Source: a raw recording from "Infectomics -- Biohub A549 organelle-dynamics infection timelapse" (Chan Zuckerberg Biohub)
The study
Live A549 human lung adenocarcinoma cells carrying fluorescent reporters were filmed in 3D on Mantis, a combined label-free and light-sheet microscope, in three conditions: uninfected, Zika virus (MOI 5) and Dengue virus (MOI 5), with 81 fields per condition.

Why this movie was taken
It is one of many fields of the uninfected control, well B2 (no virus or vehicle added), the comparison for the infected wells. It was not chosen for any event and may be uneventful. Left panel: fluorescence, green = CAAX-mScarlet (plasma membrane), magenta = H2B-IFP (nucleus). Right panel: label-free phase of the same field, one plane. There are 11 frames, 120 min apart, from 5 h to 25 h after the other wells were infected (taking the archive's time as that of the first frame). Scale 0.260 µm per pixel. Fluorescence is a projection that may not span the cells' whole depth, reduced in size, gamma 0.7, with fixed contrast; the brightest parts can saturate. Bleaching, drift and focus are not corrected. Fields of one well can overlap, so they are not independent replicates.

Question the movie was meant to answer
How do the shape, membrane, nuclei, divisions and number of uninfected cells behave over these 20 h, as a baseline for the infected wells?

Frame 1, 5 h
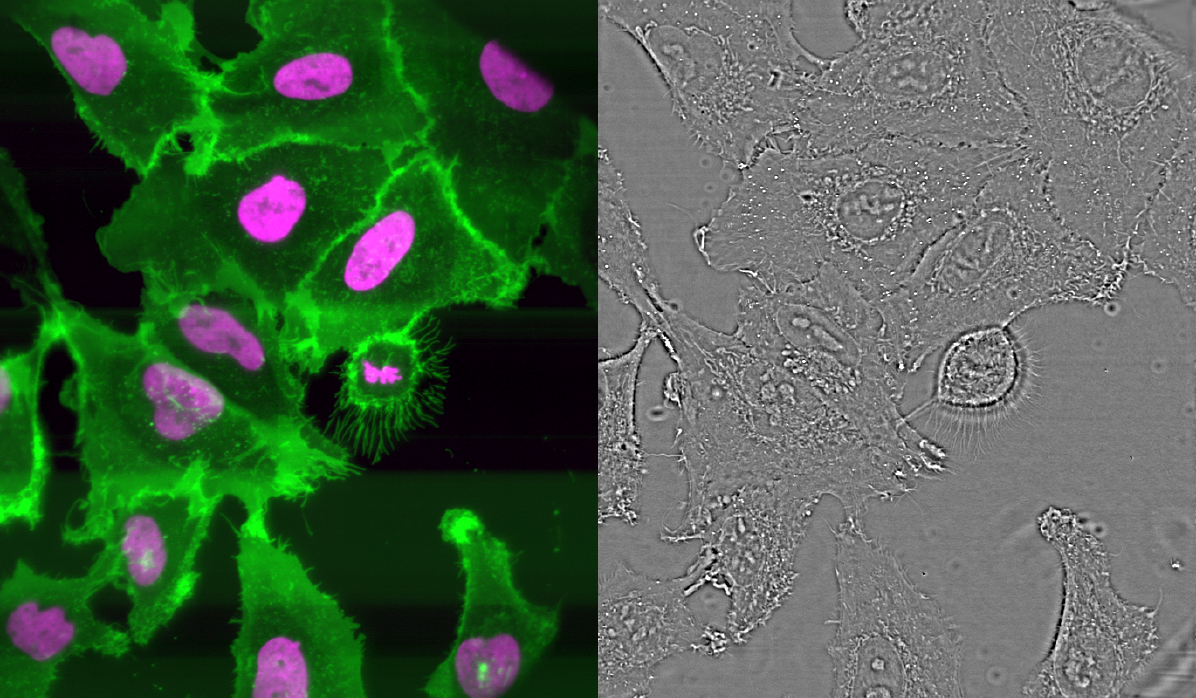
These A549 cells, a lung adenocarcinoma line with epithelial character, spread on the substrate, adhere loosely to neighbours, crawl into free space and divide. CAAX-mScarlet, anchored by its lipid tail mainly in the inner leaflet of the plasma membrane, reports cell outline, protrusions and some internal vesicles; H2B-IFP sits in nucleosomes and reports nuclear shape and chromosome condensation. Dengue and Zika replicate on remodelled ER membranes and can stress or kill host cells, so this uninfected well shows how much shape change, division and loss occurs without virus.

The culture is now healthy-looking, subconfluent and proliferating. About a dozen interphase nuclei, smooth or gently lobed, lie in broad, thin cells. CAAX signal is strongest along contacts, where membranes meet, overlap or ruffle, and phase shows nucleoli and granules, probably organelles and lipid droplets, clustered around nuclei. Cells bordering the gaps carry spikes and tapered ends, consistent with migration.

One cell is in mitosis: it has rounded up, and its H2B has condensed into a short, ragged bar, suggesting late prometaphase or metaphase. Retraction fibres fan out from it, mostly toward open substrate; such fibres normally preserve adhesion and guide respreading. Its division should be finished well before the next frame, two hours later.

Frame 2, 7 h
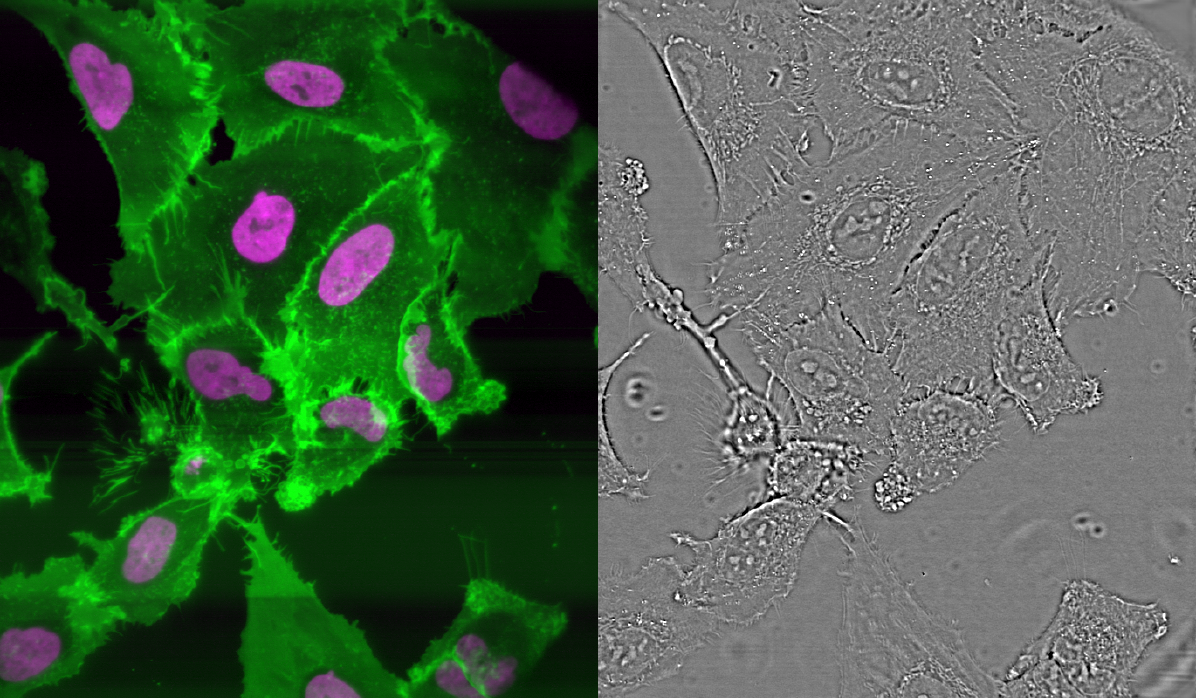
The mitotic cell has almost certainly completed division: where it was rounded, two small cells now lie side by side, already reattached and spreading. Their curved, decondensed nuclei, with CAAX-rich membrane beside them, suit early G1, when chromatin re-expands around the former spindle pole. Each daughter has a ruffled lobe at its free edge, probably re-forming polarity and crawling outward.

The broad neighbour with the lobed nucleus has given up its spread shape. In its place phase shows two joined, refractile rounded bodies, with retraction fibres and a thick strand still tethered to cells beyond. This may be a second division caught in cytokinesis, but only one small, dim H2B patch is visible, and vesicles or blebs lie alongside. Death by apoptosis is therefore possible, as is chromatin lying outside the projected depth; respreading or fragmentation should tell.

Elsewhere, the cell at the lower margin has pulled in its long process, showing that uninfected cells also retract sharply.

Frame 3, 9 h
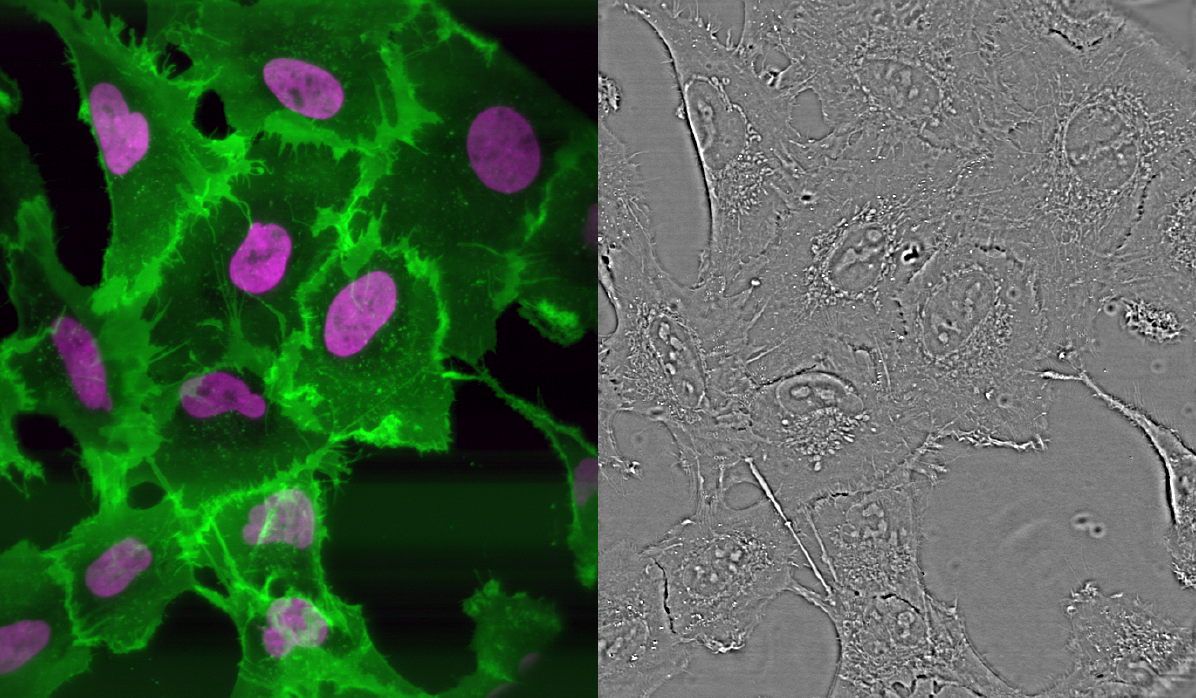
The rounded pair has most likely finished dividing, which weakens the apoptosis reading. Its refractile bodies are gone with no obvious debris, and two small, flattened cells now sit just below, touching, with intact, lobed, decondensed nuclei. CAAX-rich membrane lies over those nuclei, as it did over the first daughters at 7 h, which suits early G1 cells still thick and respreading. Two-hour sampling leaves the lineage uncertain: one of these cells could be an earlier daughter that moved.

The earlier daughters have left their places beside the large oval nucleus. One may be the cell now at the far edge, trailing a long, thin tail back toward the group; such tails form when the front advances faster than the rear releases its adhesions.

The neighbour with the bent nucleus has spread into the vacated space, and a cell with an elongated nucleus now occupies the former gap beside it. Broad CAAX-bright bands there suggest overlapping lamellae, so uninfected cells rebuild contacts within hours.

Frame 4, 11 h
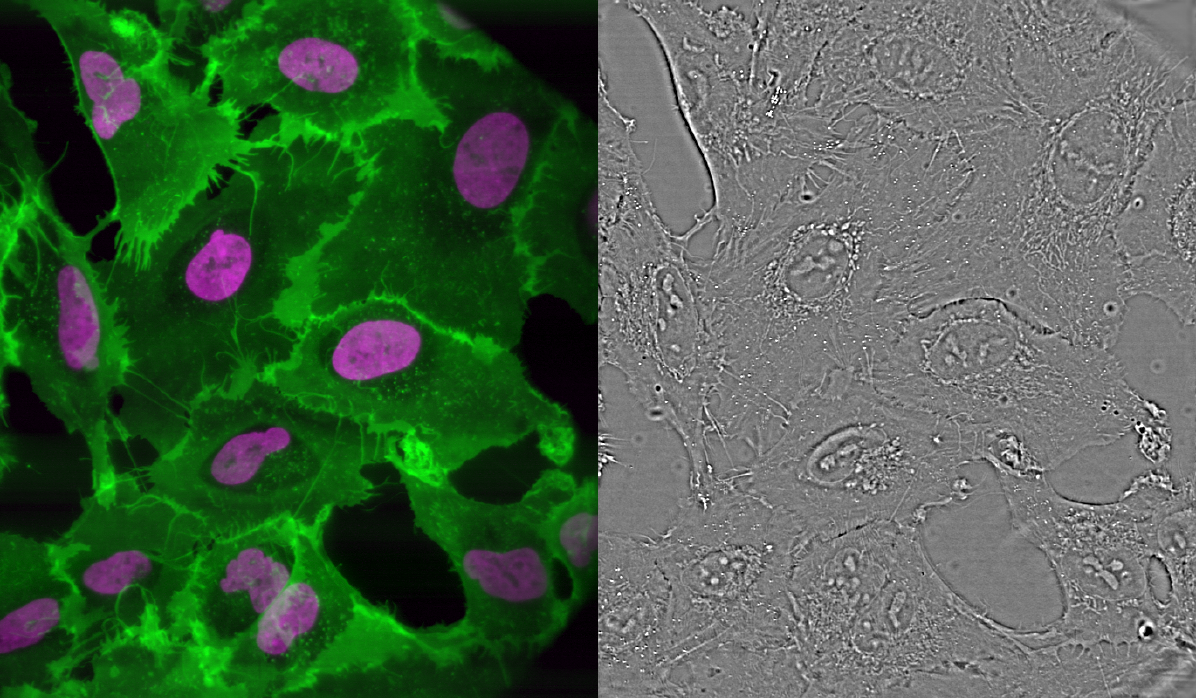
The sheet is closing its gaps by migration rather than by division: no cell is rounded or has condensed chromatin, and none is clearly dying. The cell at the lower margin has moved inward, bringing its nucleus into view and pushing a broad process up to the large oval-nucleus cell. The process ends in a CAAX-rich, folded tip that looks vesicular in phase, probably actin-driven ruffles and possibly macropinosomes.

The oval-nucleus cell has stretched toward the same space, and its nucleus has turned with the cell's new long axis, probably through cytoskeletal coupling. In the bent-nucleus cell, granules still gather in the nuclear hollow, a likely centrosome-Golgi region. Thin membrane threads now span to its neighbour, probably retraction fibres left as their contact opened.

The presumed daughters' nuclei overlap in projection, but a CAAX-rich boundary between them argues against one binucleate cell. One is smoother; the other remains deeply lobed, so its shape is not just a brief mitotic-exit stage and may reflect imperfect nuclear reassembly.

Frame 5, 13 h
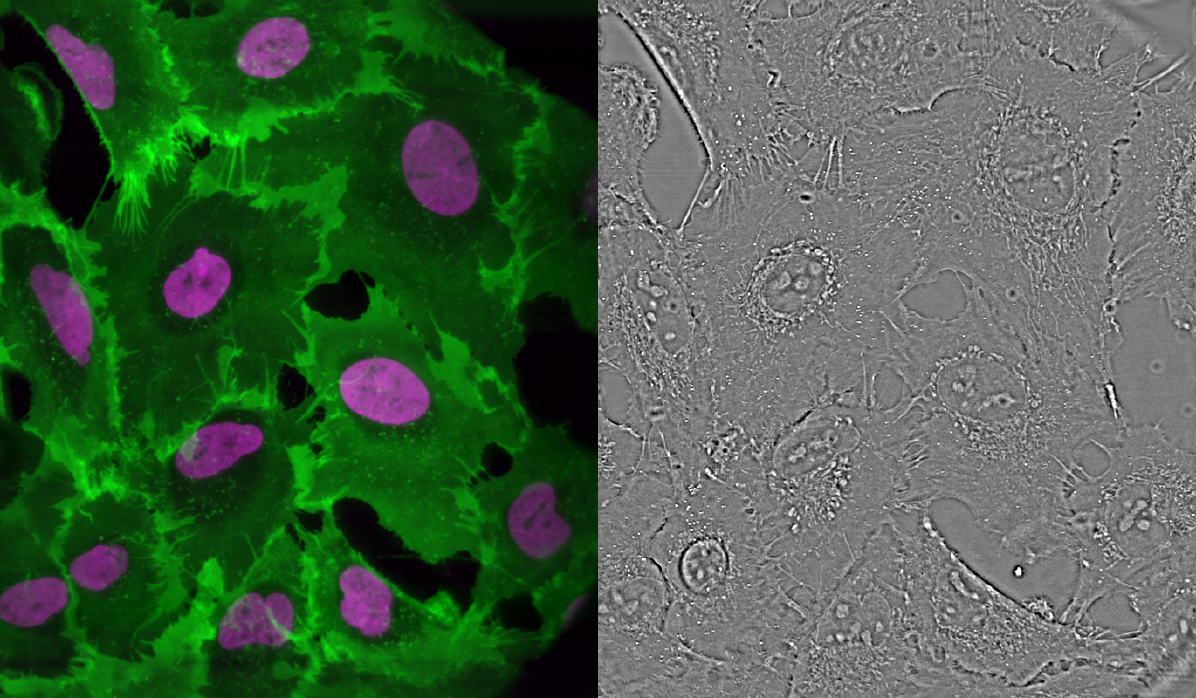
Migration goes both ways, but the sheet is still gaining ground: two new openings flank the oval-nucleus cell, yet bare substrate falls from about 10% of the field at 11 h to about 6%, so the gap closure has continued overall. The oval-nucleus cell covers much of the large lower gap as it spreads, and its nucleus turns again. The lower-margin cell has withdrawn its folded process and moved back outward. The upper-left cell has also drawn back, leaving a fan of parallel, CAAX-rich retraction fibres where its edge was still attached. These local losses probably reflect contractility exceeding adhesion at weak contacts.

The presumed daughters have moved apart into separately bounded cells, which strengthens the case against one binucleate cell. One nucleus remains cleft. The bent nucleus, by contrast, has straightened, so much of its curvature was probably reversible deformation, perhaps from cytoskeletal forces.

No cell is in mitosis or clearly dying. One lower-left nucleus has gained a sharp rim in phase, perhaps because its cell is thickening before division, but its chromatin is uncondensed and its nucleoli persist.

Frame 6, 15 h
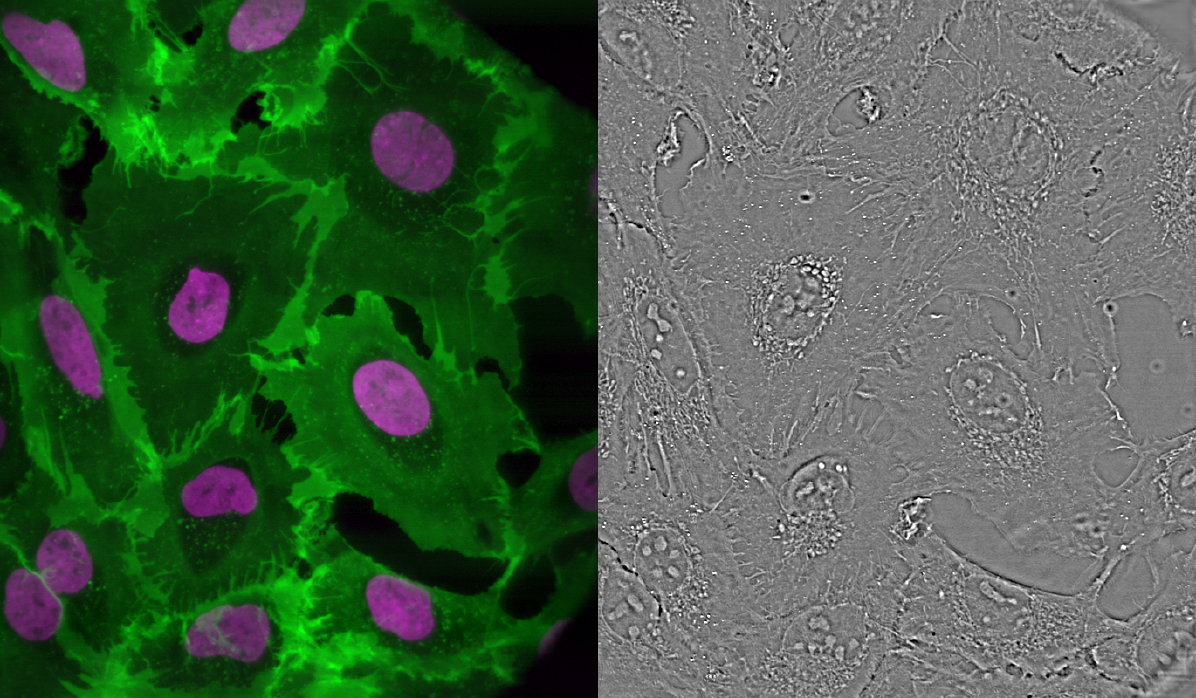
The large upper-right cell may be preparing to divide. Its nucleus has lost the branched nucleoli that phase showed at 13 h, leaving a threadlike texture; its H2B is mottled and its outline slightly smaller, about 350 rather than 385 µm². Late G2 or early prophase would explain this, although the cell is still spread.

Elsewhere the sheet keeps exchanging one opening for another, with bare area little changed. The upper-left gap has shrunk to a slit as the far-left cell spread into it, its edge carrying a CAAX-rich ruffle that looks vesicular in phase. The upper-left fan of retraction fibres has given way to a broad, tangled overlap with the cell below. Meanwhile the right-hand cell has crawled outward, and the oval-nucleus cell, its nucleus turned again, still borders several gaps.

The sharp-rimmed lower-left nucleus now looks larger in outline and flatter, with nucleoli intact, so its cell probably respread rather than entering mitosis. It touches its neighbour's nucleus, but a CAAX-rich line separates them. The presumed daughters are farther apart, and the cleft nucleus is shallower, so part of that cleft was probably deformable.

The central nucleus keeps a small knob whose H2B is as bright as the rest. Blebs studied elsewhere hold about half the DNA density of the nuclear body (PMC11883270), so a small lobe of ordinary chromatin is more likely than a classical bleb.

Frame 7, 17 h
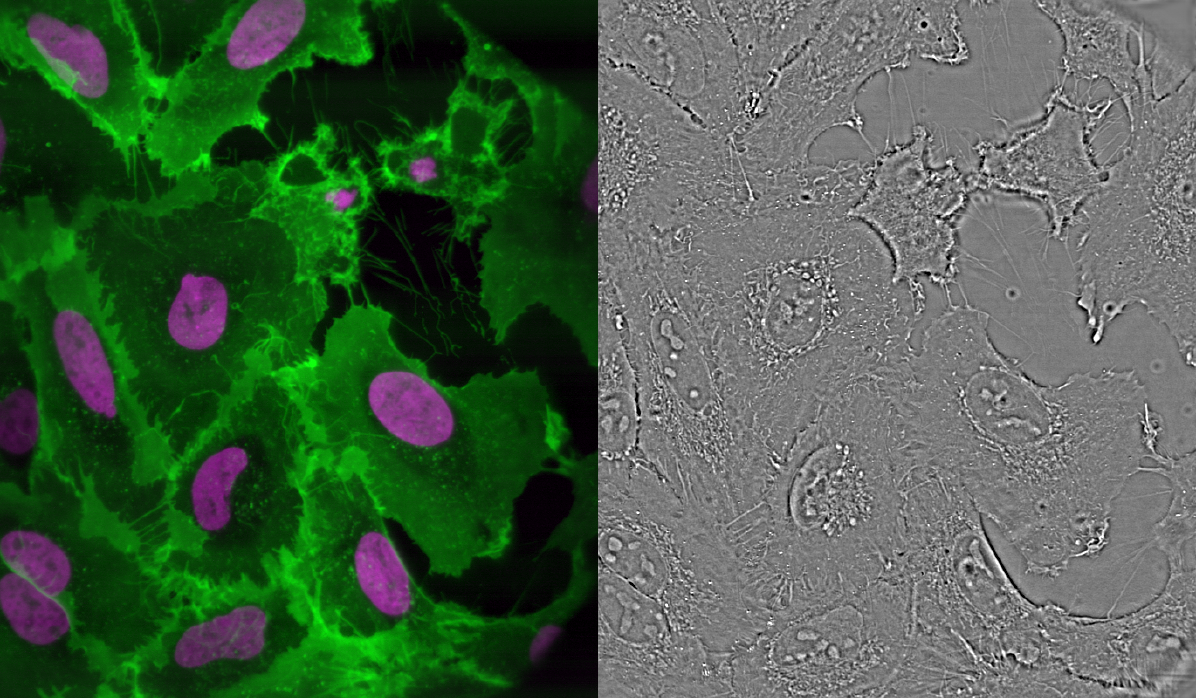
The large upper-right cell has divided, the clearest division since the early frames. Its single nucleus, about 350 µm² and without clear nucleoli at 15 h, has given way to two compact H2B masses of about 40 µm² each, in neighbouring cells that still meet at a narrow junction. This suggests telophase or very early G1; an intercellular bridge may persist there, though no midbody is resolved. The paired, equally bright masses and reattaching cells argue against apoptosis.

Mitotic rounding emptied much of the parent's footprint, roughly doubling the bare area of the field and leaving long CAAX-positive retraction fibres across the substrate. Both daughters are angular and ruffled, probably respreading with membrane still folded. Daughters of other cultured cells respread along such fibres to reoccupy the mother's footprint (PMC7614879). This large gap is therefore a normal product of division.

Elsewhere, the oval-nucleus cell has advanced into the lower gap, and the left-hand slit has closed. The cleft nucleus is now drawn out with only a shallow bend beside clustered granules, further evidence of deformability.

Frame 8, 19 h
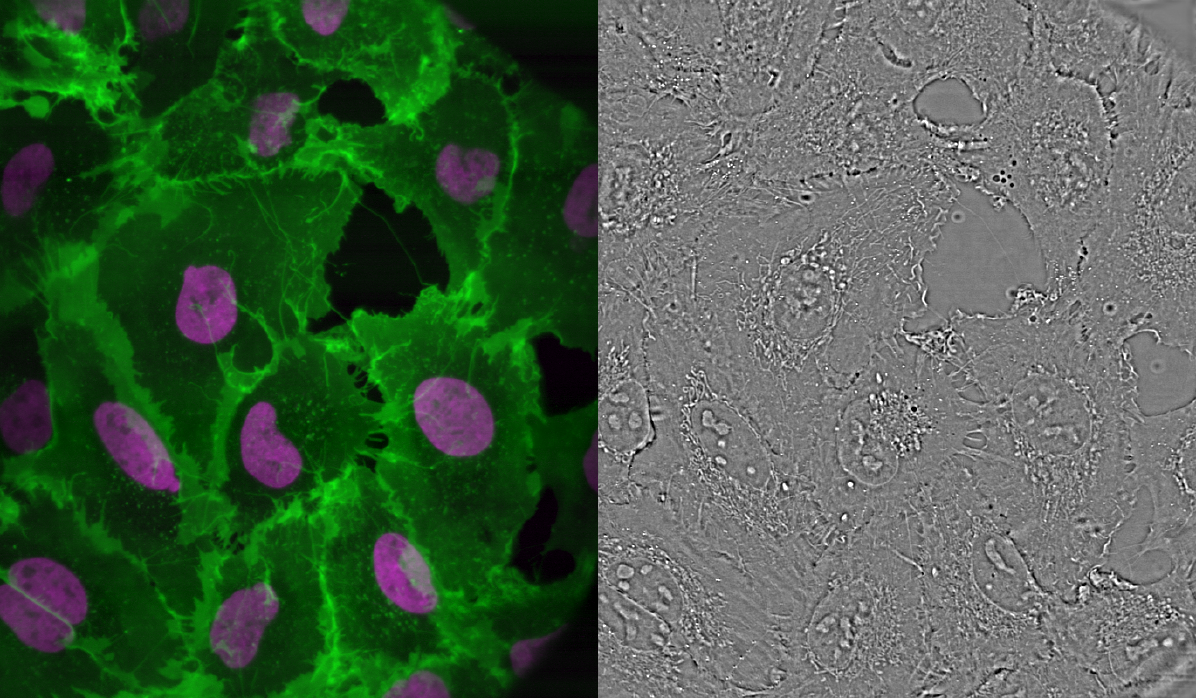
The two daughters have completed the return from mitosis to a spread, early G1 state, which confirms the 17 h division and rules out apoptosis for this pair. Their chromatin has decondensed about fourfold in projected area, to roughly 165 and 190 µm², and H2B looks dimmer because the same histones now occupy more volume. Their total H2B signals match, as expected of sisters; both totals rose, so some chromatin was probably outside the projected depth at 17 h. Both nuclei are indented, the right one deeply notched, so newly re-formed nuclei can be lobed without virus; this frame cannot show whether the lobes last.

As they flattened, the daughters moved apart and rejoined their neighbours, probably using adhesions and membrane retained through rounding. The central cell also advanced, and together they have reduced the division gap to two smaller openings. Most retraction fibres no longer cross bare substrate. Some threads lie within the area the central cell now covers, so advancing cells may be overrunning them; one long tether still spans the hole.

The sheet is not sealed, however: the bent-nucleus and oval-nucleus cells have small new slits between them, bridged by CAAX-positive strands, consistent with tension on their contact. No cell is in mitosis or clearly dying.

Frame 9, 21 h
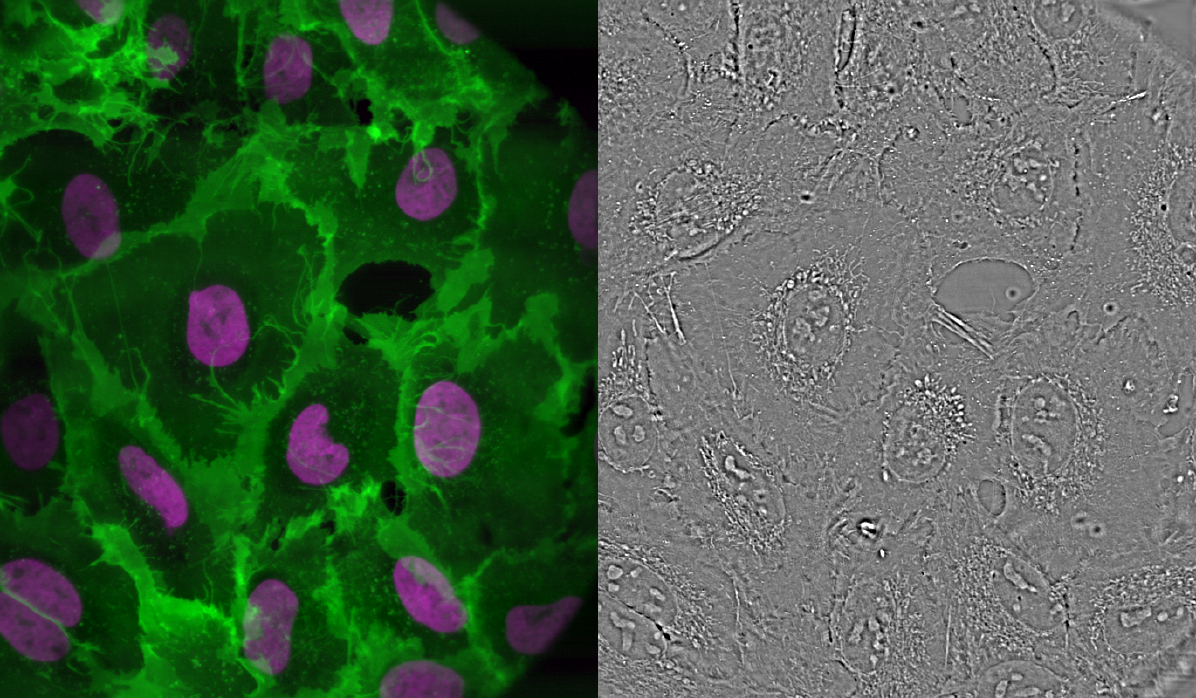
The sheet is sealing most of the division gap by spreading and crawling, again without new mitosis: no cell is rounded and no H2B is condensed. The right daughter has moved inward and flattened over much of the bare substrate, leaving one smaller opening, while the other daughter has probably moved up and away. The far-left cell has advanced toward the central cell, forming broad CAAX-rich bands with it that suggest overlapping lamellae. The long tether across the gap is gone, and cells have also covered most of the right-hand gaps, so only 1 to 2% of the field is still bare.

Both likely daughter nuclei are now smooth ovals and have enlarged further, so their early G1 indentations were largely transient rather than lasting defects of reassembly. The central nucleus's knob is smaller, so it too is partly reversible. The bent nucleus, in contrast, has folded more deeply around its granules, consistent with local pressure or pulling near a centrosome-Golgi region. The slits beside it have closed, but a new hole has opened just below, so contacts are still turning over.

